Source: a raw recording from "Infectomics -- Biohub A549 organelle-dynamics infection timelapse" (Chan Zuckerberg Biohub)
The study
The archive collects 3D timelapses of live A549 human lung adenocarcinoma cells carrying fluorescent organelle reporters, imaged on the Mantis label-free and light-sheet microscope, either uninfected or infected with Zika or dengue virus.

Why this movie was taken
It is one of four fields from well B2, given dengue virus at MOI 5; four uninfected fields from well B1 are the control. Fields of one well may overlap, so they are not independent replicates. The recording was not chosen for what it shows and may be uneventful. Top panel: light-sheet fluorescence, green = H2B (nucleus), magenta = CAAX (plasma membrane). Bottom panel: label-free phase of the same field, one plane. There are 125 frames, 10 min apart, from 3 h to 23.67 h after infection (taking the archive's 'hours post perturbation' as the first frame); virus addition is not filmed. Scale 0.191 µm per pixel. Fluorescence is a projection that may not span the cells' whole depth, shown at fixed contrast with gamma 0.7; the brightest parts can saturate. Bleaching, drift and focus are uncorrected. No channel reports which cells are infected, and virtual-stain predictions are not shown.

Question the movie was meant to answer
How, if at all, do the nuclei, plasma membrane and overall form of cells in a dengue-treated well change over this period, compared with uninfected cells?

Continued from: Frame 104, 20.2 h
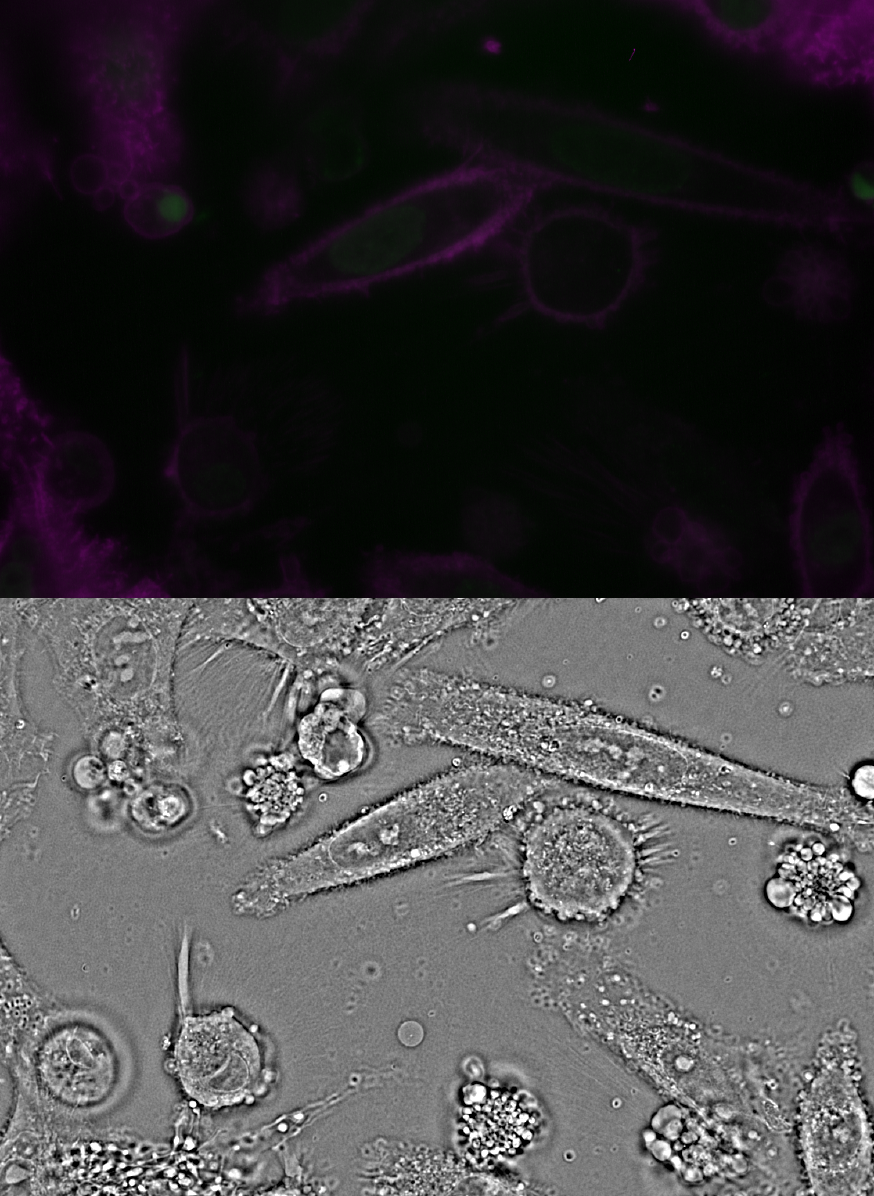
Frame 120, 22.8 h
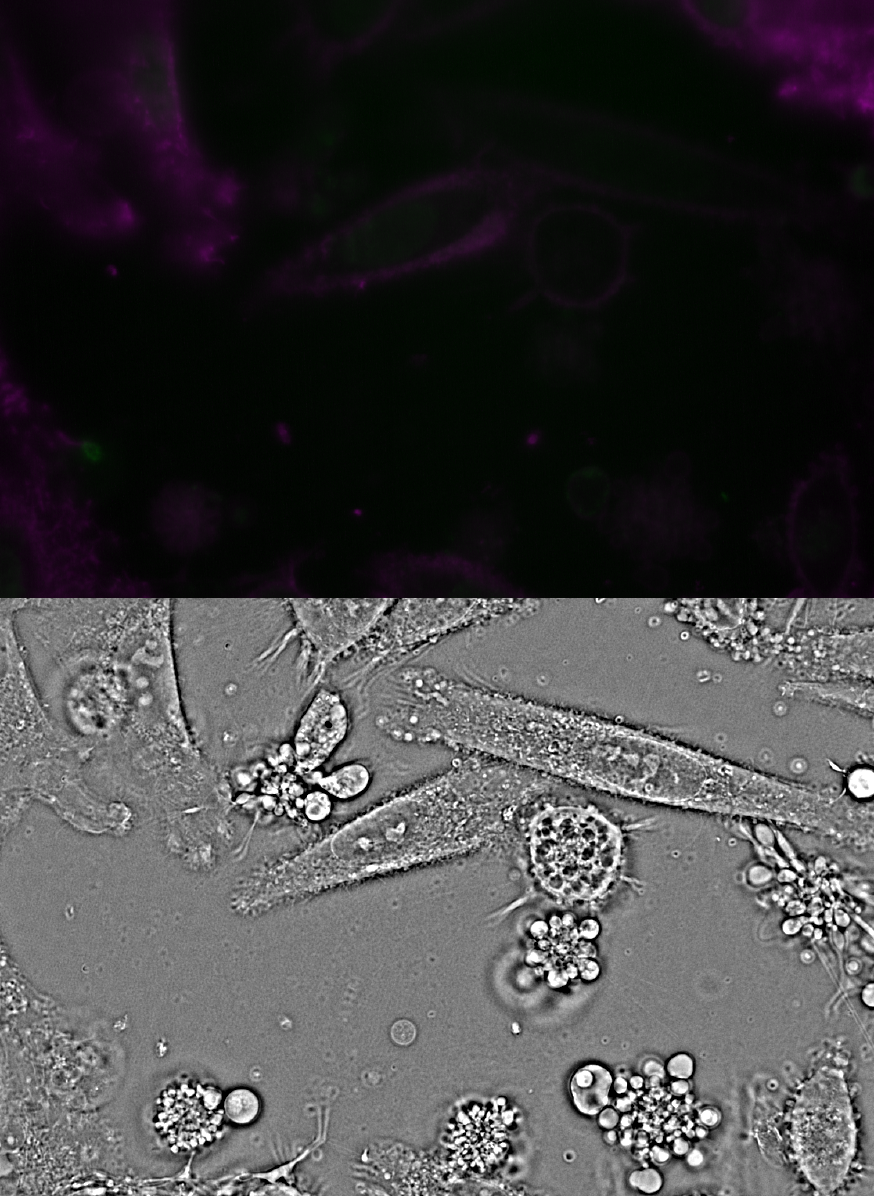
Death continues. The rounded upper bright cell, held by a long retraction fibre, blebs at 20.3 h, and the flat cell below the H2B-negative one stays attached until 21.5 h, then is a grape-like cluster by 21.8 h. The same abrupt, probably caspase-driven contraction fits both. The two blebbed masses of the upper-left corpse draw together into one by 20.5 h, while the right-hand corpse loosens into separate vesicles and strands, as in apoptotic disassembly. The rounded lower sister loses its CAAX outline and its sharp phase image by about 21.8 h; rupture is likely, though it may have lifted out of focus.

The H2B-negative cell takes a slower route: it shrinks, loses many retraction fibres and fills with coarse vacuoles, conspicuous from 21.5 h. No metaphase or cleavage appears, so early death now fits better than mitosis. Swollen endolysosomes or ER are possible sources.

Survivors remain active. The upper-left flat cells, one of them formed in the 16.5 h division, push lamellae into vacated substrate, and the upper sister's apoptotic remnant, now a granular body, moves inward over one of them; carriage on its surface or engulfment could explain this. Both spindles keep their nucleoli and barely move. Dengue cytopathology is unproven.

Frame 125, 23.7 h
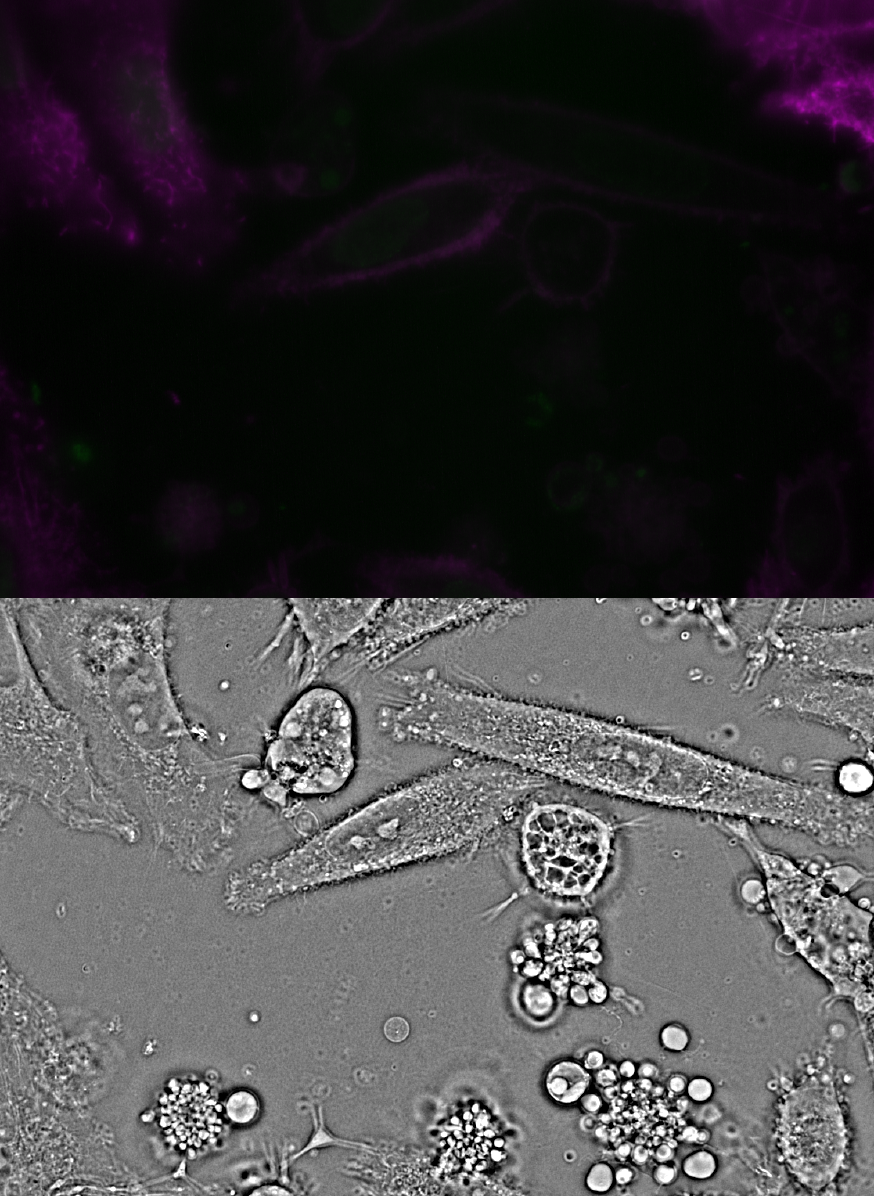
Two corpses pull together into single bodies, but their nuclei are in pieces. At the right, the vesicles and strands merge stepwise into one coarse, triangular body by 23.5 h, with its tapered end at the upper spindle's edge; the blebbed mass left of the spindles becomes a smooth, vacuolated oval with few blebs. By 23.7 h each holds several separate H2B-positive globules in place of one nucleus. Fragmented chromatin fits late apoptosis and makes recovery unlikely, so the smoother outlines are probably blebs retracting as myosin contraction fades, or coalescing as the dying cells swell in secondary necrosis.

The H2B-negative cell shrinks slightly while its vacuoles enlarge into a coarse meshwork, probably by fusion, supporting non-apoptotic injury. The large lower corpse sheds a free vesicle from 23.3 h and carries H2B in some of its outer blebs, consistent with apoptotic-body release.

Survivors persist: both spindles keep nucleoli, and the granular body shifts off an upper-left cell's intact nucleus. The well ends with extensive, mixed death. Rounded, blebbed and vacuolated cells are present in the uninfected fields too, so dengue's share is not established.

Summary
A549 cells spread and crawl by coupling protrusion and adhesion to actomyosin contraction; dengue copies its RNA in the cytoplasm, so H2B and CAAX report it only indirectly. From 3.0 to 5.5 h the culture behaved as a healthy, cycling epithelial line: two probable sister cells left mitosis, their nuclei swelling to about 170 and 205 µm², blebbed briefly and respread, while neighbours overlapped and closed gaps. From 5 to 12 h the central sheet parted, one cell's nucleus advanced about 35 µm and then reversed by 13 µm as another cell arrived, and a likely second division occurred across the open substrate. From about 11 h cells narrowed and their margins became beaded; the lower sister was compact and granular by 14.8 h, when the H2B-negative cell abruptly withdrew its lamella. Another cell left mitosis at 16.5 h. Collapse into bleb clusters took the upper sister at 17.3 h and seven more cells by 21.8 h, with condensed or fragmented H2B in several. The lower sister and the H2B-negative cell instead shrank and vacuolated. By 23.7 h two spindles and several flat cells survived.

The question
Overall form changed most: overlapping, spread cells (3.0–5.5 h) became narrow, beaded cells (14.8 h), then bleb clusters, vacuolated bodies and a few survivors (17.3–23.7 h). Plasma membrane passed from broad lamellae to retracted edges and membrane-bound blebs. Most nuclei kept their shape and nucleoli until collapse; H2B then condensed in two cells at 17.3–17.5 h and lay in fragments in later corpses. Uninfected cells changed in much the same way: in the four control fields they also narrowed, beaded, retracted, rounded and sometimes blebbed or vacuolated, with strongly textured phase area rising from 6–11% to 41–48% of the field, against 8% to 41% here. Both wells also bleached alike. Collapse of neighbour after neighbour into grape-like clusters looked more extensive here, but it was not scored blind and one well per condition cannot establish a difference. In A549 cells at MOI 10, phosphorylation of the stress marker eIF2α was detected by 24 h after dengue infection (PMC2045667), so stress-driven death by 17 h would be early. Most of the change therefore cannot be credited to dengue; light dose or culture conditions are likely contributors, and an added effect of dengue remains possible.

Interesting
1. Sister cells died in different ways. The upper collapsed into blebs with fragmented H2B within about 20 minutes; the lower shrank over hours with smooth membrane and coarse vacuoles, as the H2B-negative cell did later. Blebbing is probably apoptotic; vacuolation could reflect swollen ER or endolysosomes, and paraptosis-like vacuolation is known from Zika (PMC6971992). I am confident of the two forms, unsure of mechanism. Caspase-3 and membrane-integrity dyes, ER and lysosome markers, and caspase inhibition would separate them.

2. Two spindles kept their nucleoli and barely moved while neighbours died, and one upper-left cell divided at 16.5 h and stayed flat to the end. They may be uninfected, infected later, or simply more stress-resistant. Survival is clear, its cause a guess. Viral NS3 or E staining at the end, or a reporter virus, plus an interferon-response reporter, would test this.

3. Narrowing and edge beading preceded many collapses by hours, but occurred in uninfected wells too, so they more likely report a shared stress, perhaps phototoxicity, than infection. Survivors also narrowed. Unilluminated wells and lower light doses, scored blind with paxillin and myosin reporters, would test it.

